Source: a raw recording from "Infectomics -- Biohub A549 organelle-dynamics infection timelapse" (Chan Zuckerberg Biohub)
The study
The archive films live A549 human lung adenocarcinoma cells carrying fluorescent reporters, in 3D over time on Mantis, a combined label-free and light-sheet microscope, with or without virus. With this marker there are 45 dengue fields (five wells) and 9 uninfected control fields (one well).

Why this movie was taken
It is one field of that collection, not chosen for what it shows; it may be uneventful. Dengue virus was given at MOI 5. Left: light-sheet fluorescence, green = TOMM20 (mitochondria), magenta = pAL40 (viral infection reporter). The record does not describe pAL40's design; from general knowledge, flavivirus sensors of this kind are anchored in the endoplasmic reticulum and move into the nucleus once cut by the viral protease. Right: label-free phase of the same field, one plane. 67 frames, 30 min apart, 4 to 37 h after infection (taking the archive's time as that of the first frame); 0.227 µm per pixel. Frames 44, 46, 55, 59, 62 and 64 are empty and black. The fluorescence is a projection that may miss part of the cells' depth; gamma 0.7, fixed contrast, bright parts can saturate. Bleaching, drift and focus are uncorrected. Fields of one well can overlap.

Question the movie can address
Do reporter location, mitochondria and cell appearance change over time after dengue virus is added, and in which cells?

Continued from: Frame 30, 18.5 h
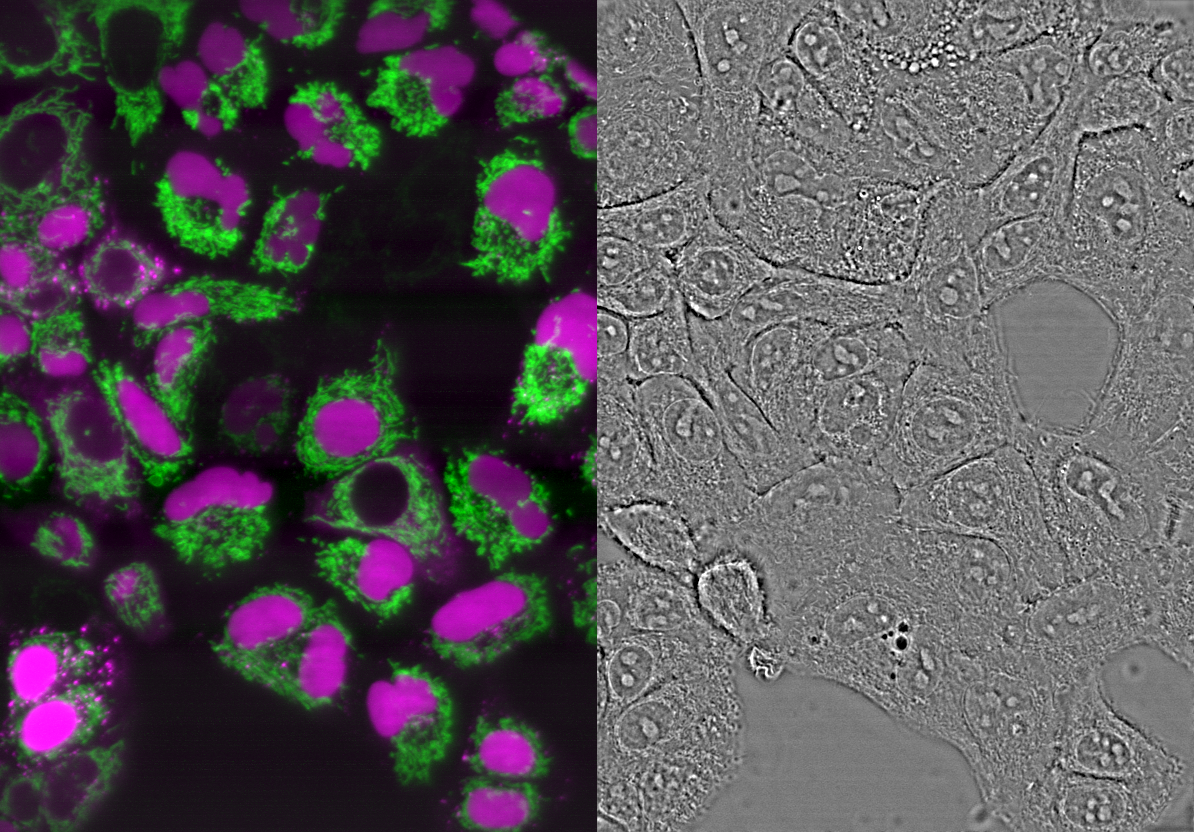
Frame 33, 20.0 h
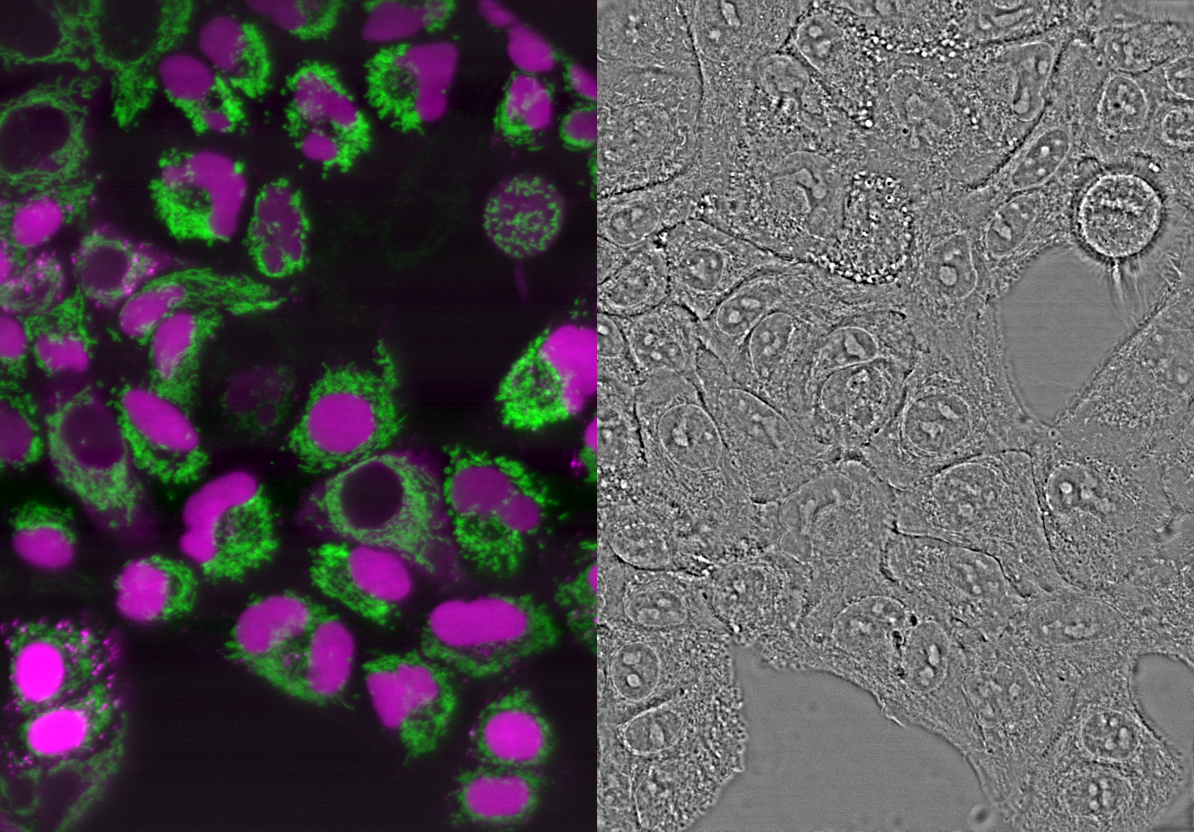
Nuclear deformation does not prevent these cells from entering mitosis. The large cell above the gap's right side, whose nucleus was notched from 16.5 h, is still flat at 19.5 h, then by 20 h has rounded on retraction fibres with a metaphase-like plate. Its pAL40 disperses and its mitochondria scatter as short pieces, as in earlier divisions. The left-edge daughters have refilled their nuclei by 19 h and flatten again.

In the cell to the left of the stacked pair, above the binucleate cell, the crescent nucleus swings around its mitochondrial mass. The two-lobed nucleus right of the stacked pair loses its sharp waist. Both support shifting cytoskeletal or organelle forces.

Positive cells' mitochondria often look shorter and chunkier than the fine tubules of the dark-nucleus cells, which include the lower stacked cell, one at the left and one at the upper left. That could be infection-linked fragmentation, but across the whole field mitochondria are no shorter than in uninfected control fields at this time, so the link is weak. The weakly positive lower sister at upper centre, born at 12.5 h with a lobed nucleus, keeps gathering refractile granules, faintly present since about 13.5 h. They may be lipid droplets or vacuoles, suggesting stress.

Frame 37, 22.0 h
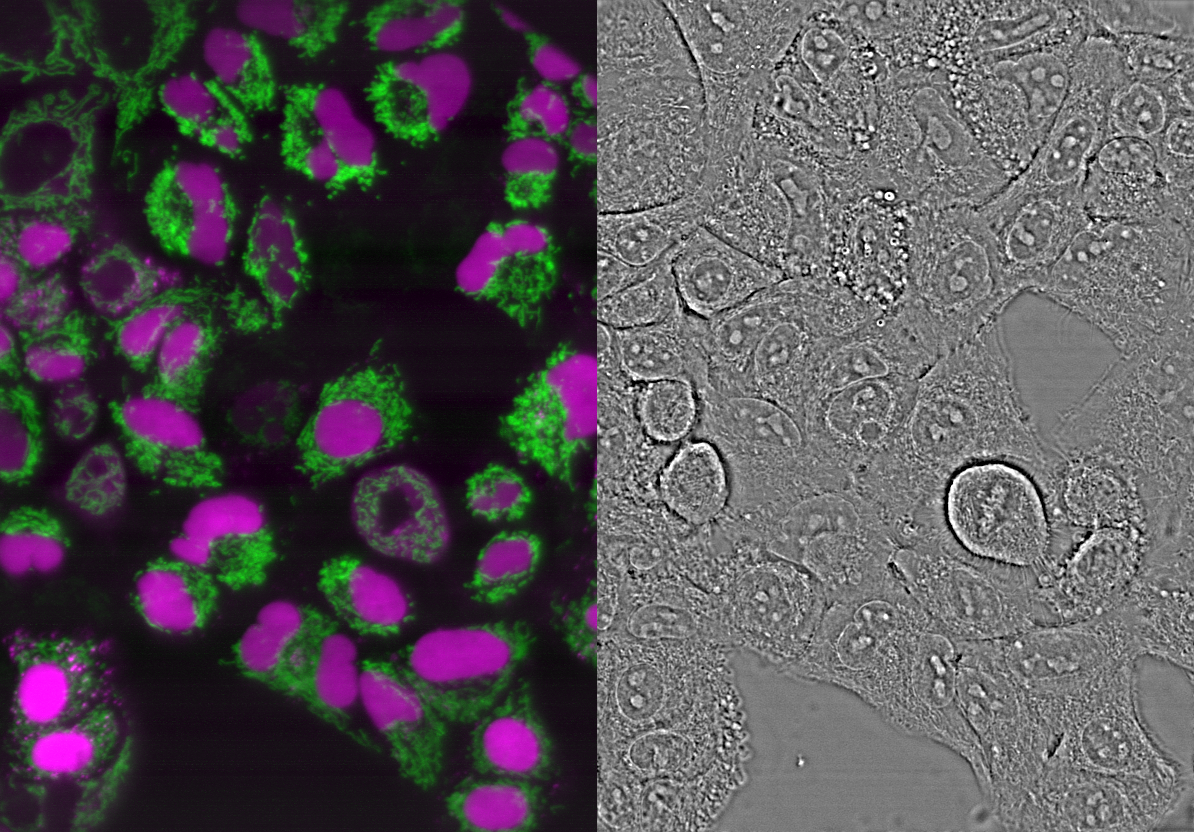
Mitosis now offers a test of what deforms the infected-looking nuclei. The large cell above the gap has divided by 20.5 h, and both daughters rapidly refill with pAL40. By 21.5-22 h the lower daughter's new nucleus is again bent around a dense mitochondrial mass. Rebuilding the nucleus therefore did not restore a lasting oval shape, which favours a persistent force from the cytoplasm, probably perinuclear organelles or cytoskeleton. The positive cell right of the lower stacked cell rounds at 21 h and has two refilled daughters by 22 h.

Dark-nucleus cells cycle too. One at the left rounds by 21.5 h and is two still-rounded daughters by 22 h, without clear nuclear pAL40. The lower stacked cell rounds by 22 h around a metaphase-like plate. If its pAL40 is uncut, its daughters should stay dark, as those of the lower-left dark cell have since about 14.5 h.

The large upper-left cell also keeps a dark nucleus and fine tubules, so by eye the chunkier networks still go with pAL40, but this remains a weak association. The granule-rich cell's nucleus becomes narrower, suggesting worsening stress.

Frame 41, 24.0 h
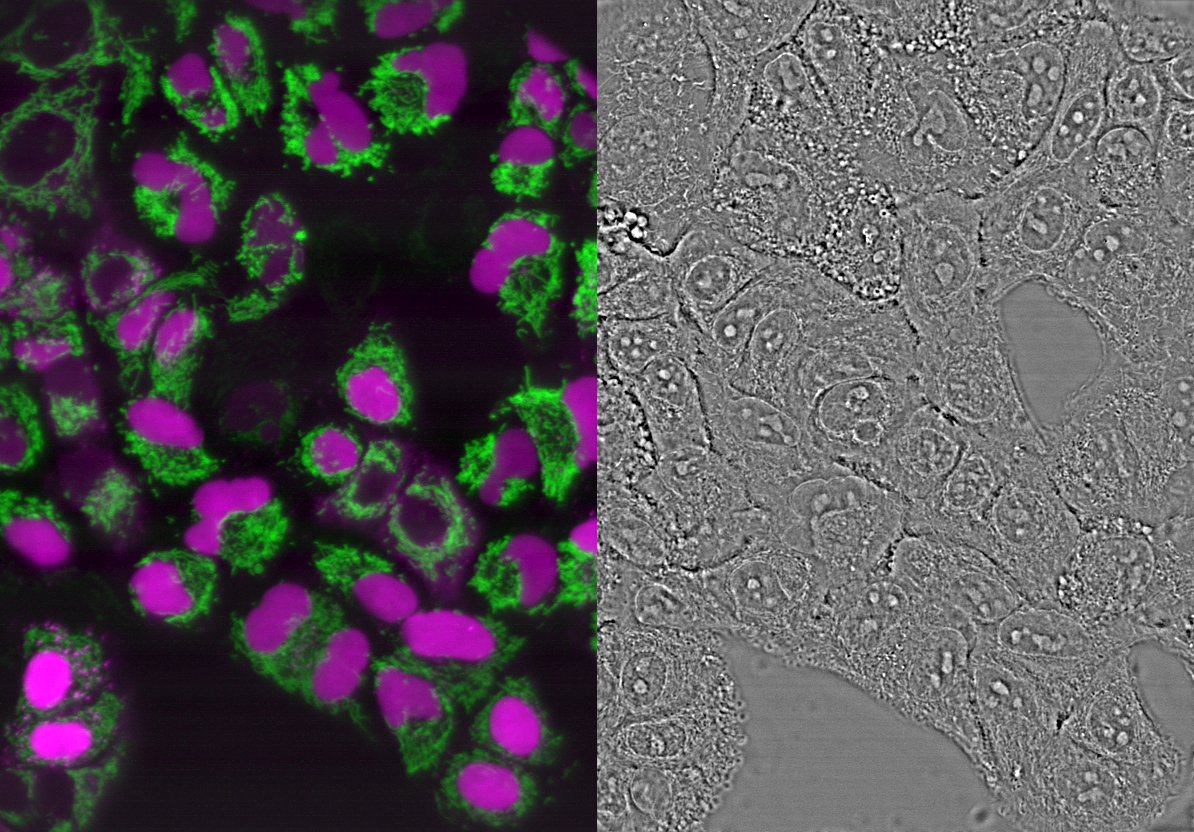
The first clear death of an infected-looking cell occurs at the left edge of the field. Its nucleus is filled with pAL40 and intact at 23.5 h; by 24 h the cell has broken into blebs and only a small pAL40 body remains. Collapse within half an hour, with blebbing, suggests apoptosis.

Two neighbouring divisions beside the gap meanwhile give a side-by-side test of the reporter. The lower stacked cell has split by 22.5 h, and both daughters still have dark nuclei at 24 h despite cytoplasmic pAL40 haze, as predicted if their reporter is uncut. The upper, positive cell rounds at 23 h, disperses its pAL40, and by 23.5 h has two daughters whose nuclei are refilling, brighter still at 24 h. Division alone therefore does not send pAL40 into nuclei; an importable, probably protease-cut pool must already exist.

The same neighbours bear on nuclear shape. The dark daughters spread with round or oval nuclei inside rings of fine tubules. The positive daughters to their right, born by 22 h, develop notched or crescent nuclei against compact mitochondrial masses by 23-24 h. This strengthens the link between infection and deformation, though the upper cell's new nuclei are still fairly smooth, so timing varies. The older crescent nucleus left of them becomes more lobed. The granule-rich cell remains attached but stressed-looking, its mitochondria sparse around a dim nucleus.

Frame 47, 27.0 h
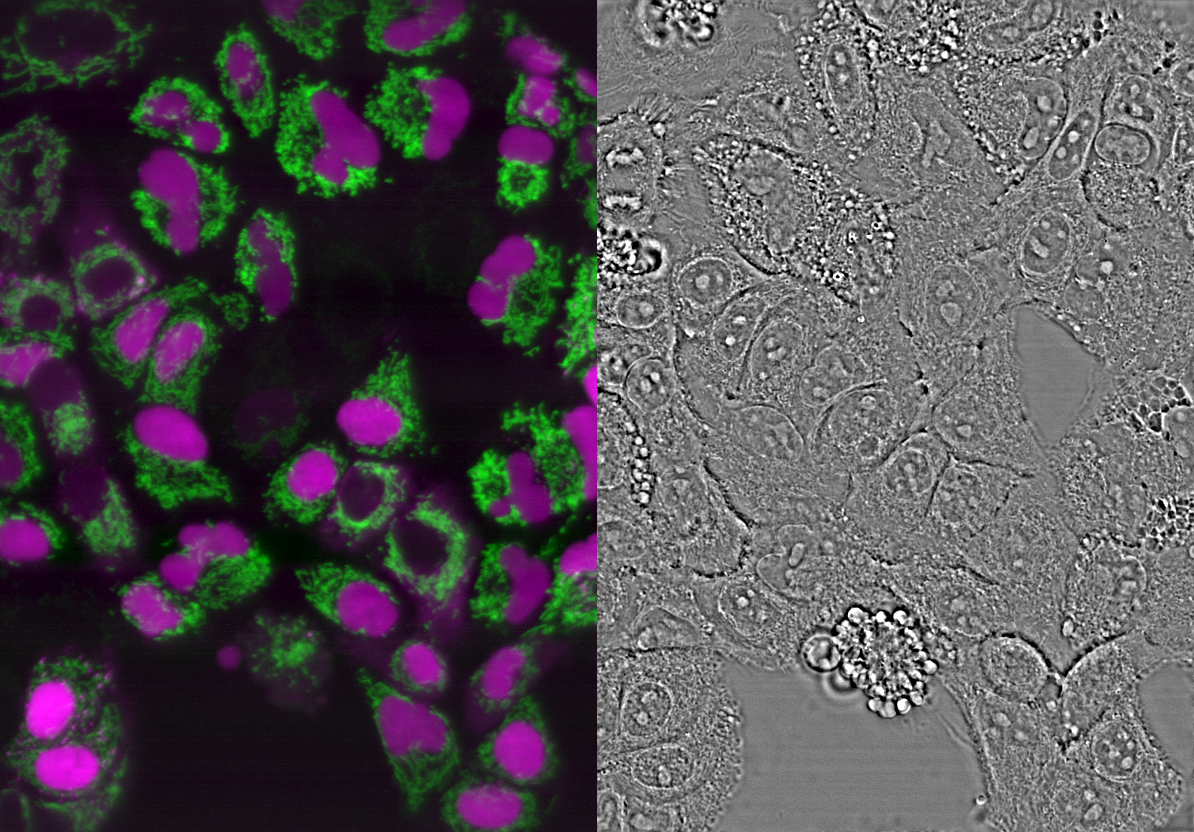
Death is now recurring among infected-looking cells. A second pAL40-positive cell at the left edge has lost its nuclear signal by 26 h, leaving blebs there. The binucleate cell, pAL40-positive since about 11 h, is still flat with two intact nuclei at 26 h. By 27 h it has collapsed into a tight cluster of blebs, with TOMM20 reduced to fragments and both nuclear pAL40 signals gone except for a faint haze and one bright body in a large bleb. This suggests apoptosis: caspases cut cytoskeletal and nuclear proteins, so the surface blebs and nuclei break up, though secondary necrosis could follow. Dengue is a plausible cause, but binucleation is a stress too. A blebbing body at the top edge at 27 h carries almost no reporter, so its infection cannot be judged.

The positive cell beside the binucleate one instead divides, leaving two pAL40-filled daughters by 27 h. The dark stacked daughters keep dark nuclei and fine tubules. The large dark upper-left cell appears to have divided too: at 27 h its place holds smaller cells drawn in on retraction fibres. Their dimmer TOMM20 is no evidence of damage, because the whole field dims at this step.

Foamy vacuoles appear in and near strongly positive cells at the right edge, possibly cytopathic swelling. The granule-rich cell's mitochondria look denser again, which argues against steady decline.

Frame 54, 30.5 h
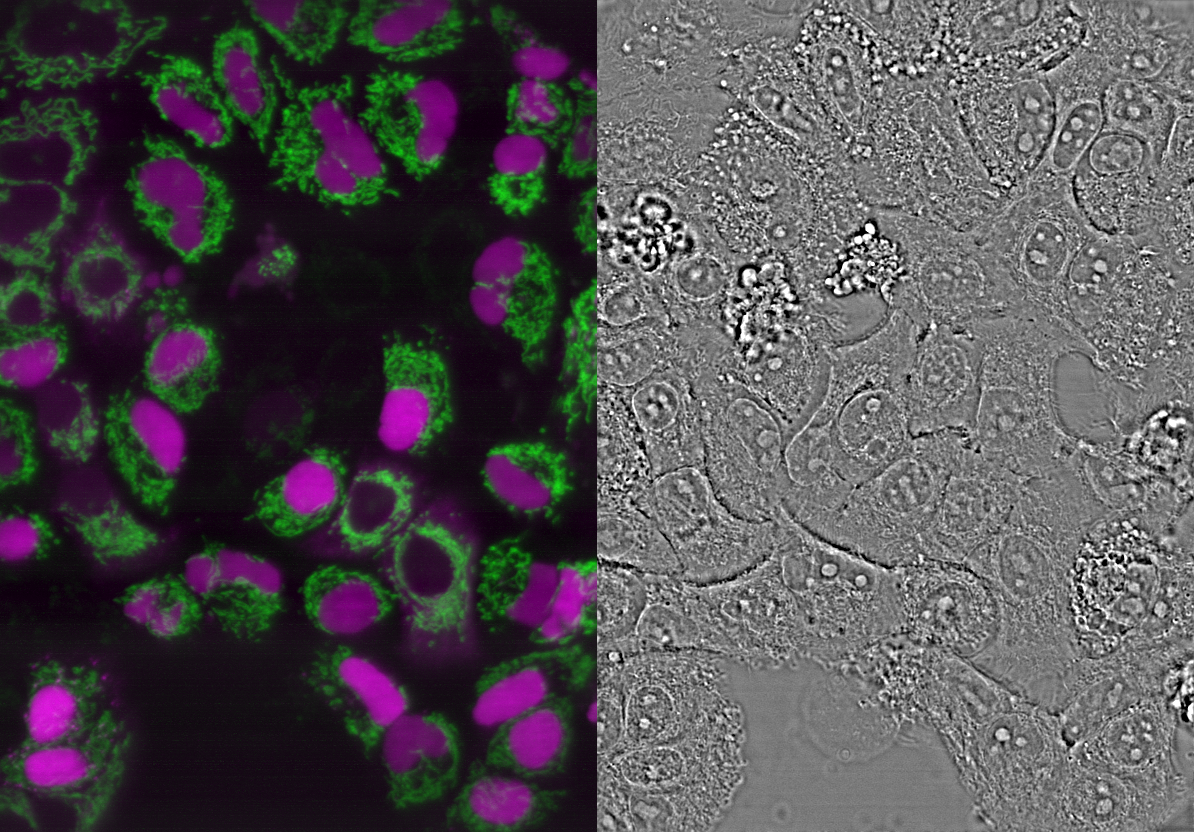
Deaths of infected-looking cells continue. The foamy positive cell at the right edge loses its nuclear pAL40 by 28 h and its mitochondrial mass by 28.5 h, as it breaks into blebs. The narrow-nucleus weak expresser at upper centre, the granule-rich cell, shrinks at 29.5 h and is a blebbed remnant by 30 h. One of the paired positive cells to its left is lost by 30.5 h, leaving TOMM20 fragments and small pAL40 bodies. Collapse within about an hour after long survival suggests apoptosis. The binucleate corpse loses nearly all fluorescence by 29 h, consistent with lysis or detachment.

Vacuoles do not always foretell death. The positive cell with a large and a small nuclear lobe develops a ring of perinuclear vacuoles, densest at about 28 h and largely gone by 29 h. The lower member of the positive pair shows one from 28 to 30 h, yet it is its partner that dies, and its ring has faded by 30.5 h. This probably marks reversible swelling of ER or endosomes under stress.

Both dark stacked daughters survive with tubular mitochondria. The dark upper-left region holds spread networks around two dark nuclei by 27.5 h, so the contraction at 27 h was a division. The blebbing cluster at the left edge has almost no reporter now but lies where two pAL40-positive cells were lost. Several surviving positive cells show threadlike mitochondria and smoother nuclei, weakening the proposed link between infection and chunky mitochondria.

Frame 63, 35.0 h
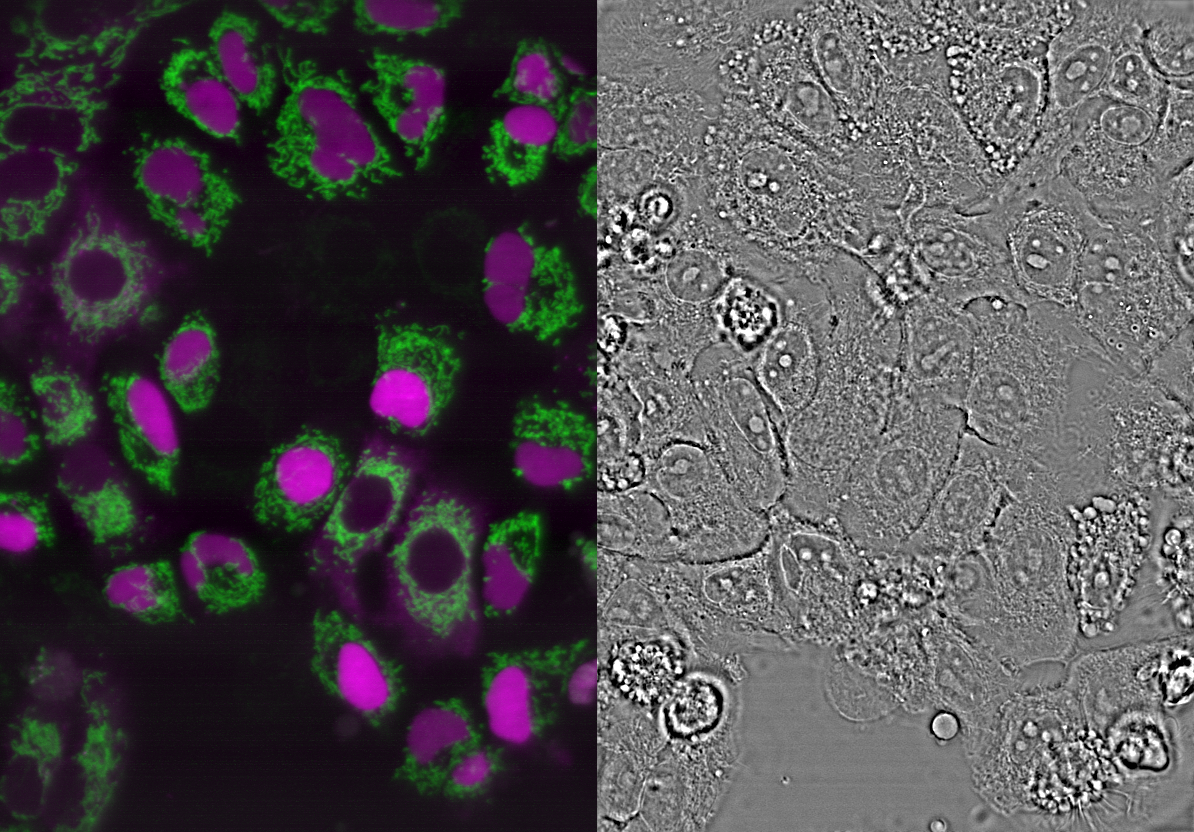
Death is now thinning the pAL40-positive population faster than before, while the followed dark-nucleus cells persist. The positive cell beside the dark stacked daughters still has a full mitochondrial network at 30.5 h, but by 31.5 h is a shrunken, blebbed body with TOMM20 in fragments. By 33.5-34 h a pAL40 body sits at its edge, and by 35 h its fluorescence is gone. A lower-right positive cell also collapses by 31.5 h, the very bright lower-left pair between 32.5 and 33.5 h, and a bottom-right cell shows a shrunken nucleus and blebs at 35 h. This suggests apoptosis followed by lysis or detachment. Infection is the probable driver: at 35 h blebbed, refractile remains cover about 8% of this field, whereas such texture stays below 2% in two uninfected control fields.

Two of the brightest central cells survive, so pAL40 level alone does not predict death. The dark stacked daughters keep tubular networks, and pAL40-hazed cytoplasm extends into the vacated space, probably a neighbour spreading. Where the bright lower-left pair died, dark-nucleus cells, probably the daughters born there at about 14.5 h, remain attached with mitochondrial networks. Surviving positive nuclei remain lobed or crescent-shaped, so the smoothing at 30.5 h was not a lasting trend.

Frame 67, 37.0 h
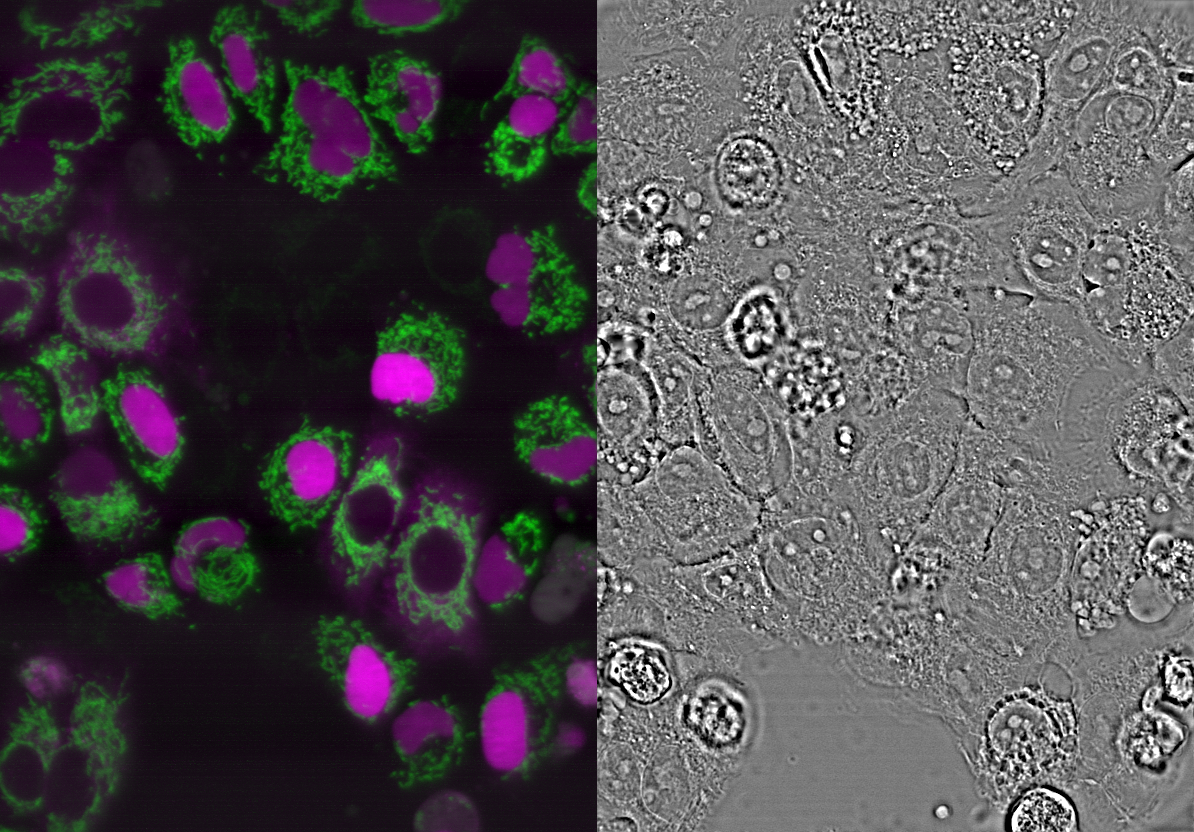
Death continues among the pAL40-positive cells, and it is abrupt. At 35 h the cell with a large and a small nuclear lobe, beside the dark-nucleus cell at upper left, and the smaller positive cell below it both have full mitochondrial networks. By 36 h both are blebbed, with scraps of TOMM20 and almost no nuclear pAL40. One of the lower-right pair, already blebbing at 35 h, rounds up and loses most signal. This again suggests apoptosis. The upper corpse then becomes a smooth sphere, and a ballooned ghost at the right edge keeps a faint haze in both channels, probably secondary necrosis with leaking membranes.

The followed dark-nucleus cells, beside the gap's old position and at lower left, keep tubular mitochondria and smooth, unindented nuclei, with nuclear pAL40 near a tenth of that in the brightest survivors. Among surviving positive cells, one right-side nucleus pinches into lobes as its cytoplasm becomes granular, and the cell right of the dark daughters retains only a small mitochondrial cap; both may be failing.

Overall, nuclear pAL40 precedes deformation and many deaths, while mitochondrial change is inconsistent. Two uninfected control fields show neither widespread nuclear filling nor mass death over the same hours, and a second dengue field shows both, so infection is the likely cause, although no viral stain identifies it cell by cell.

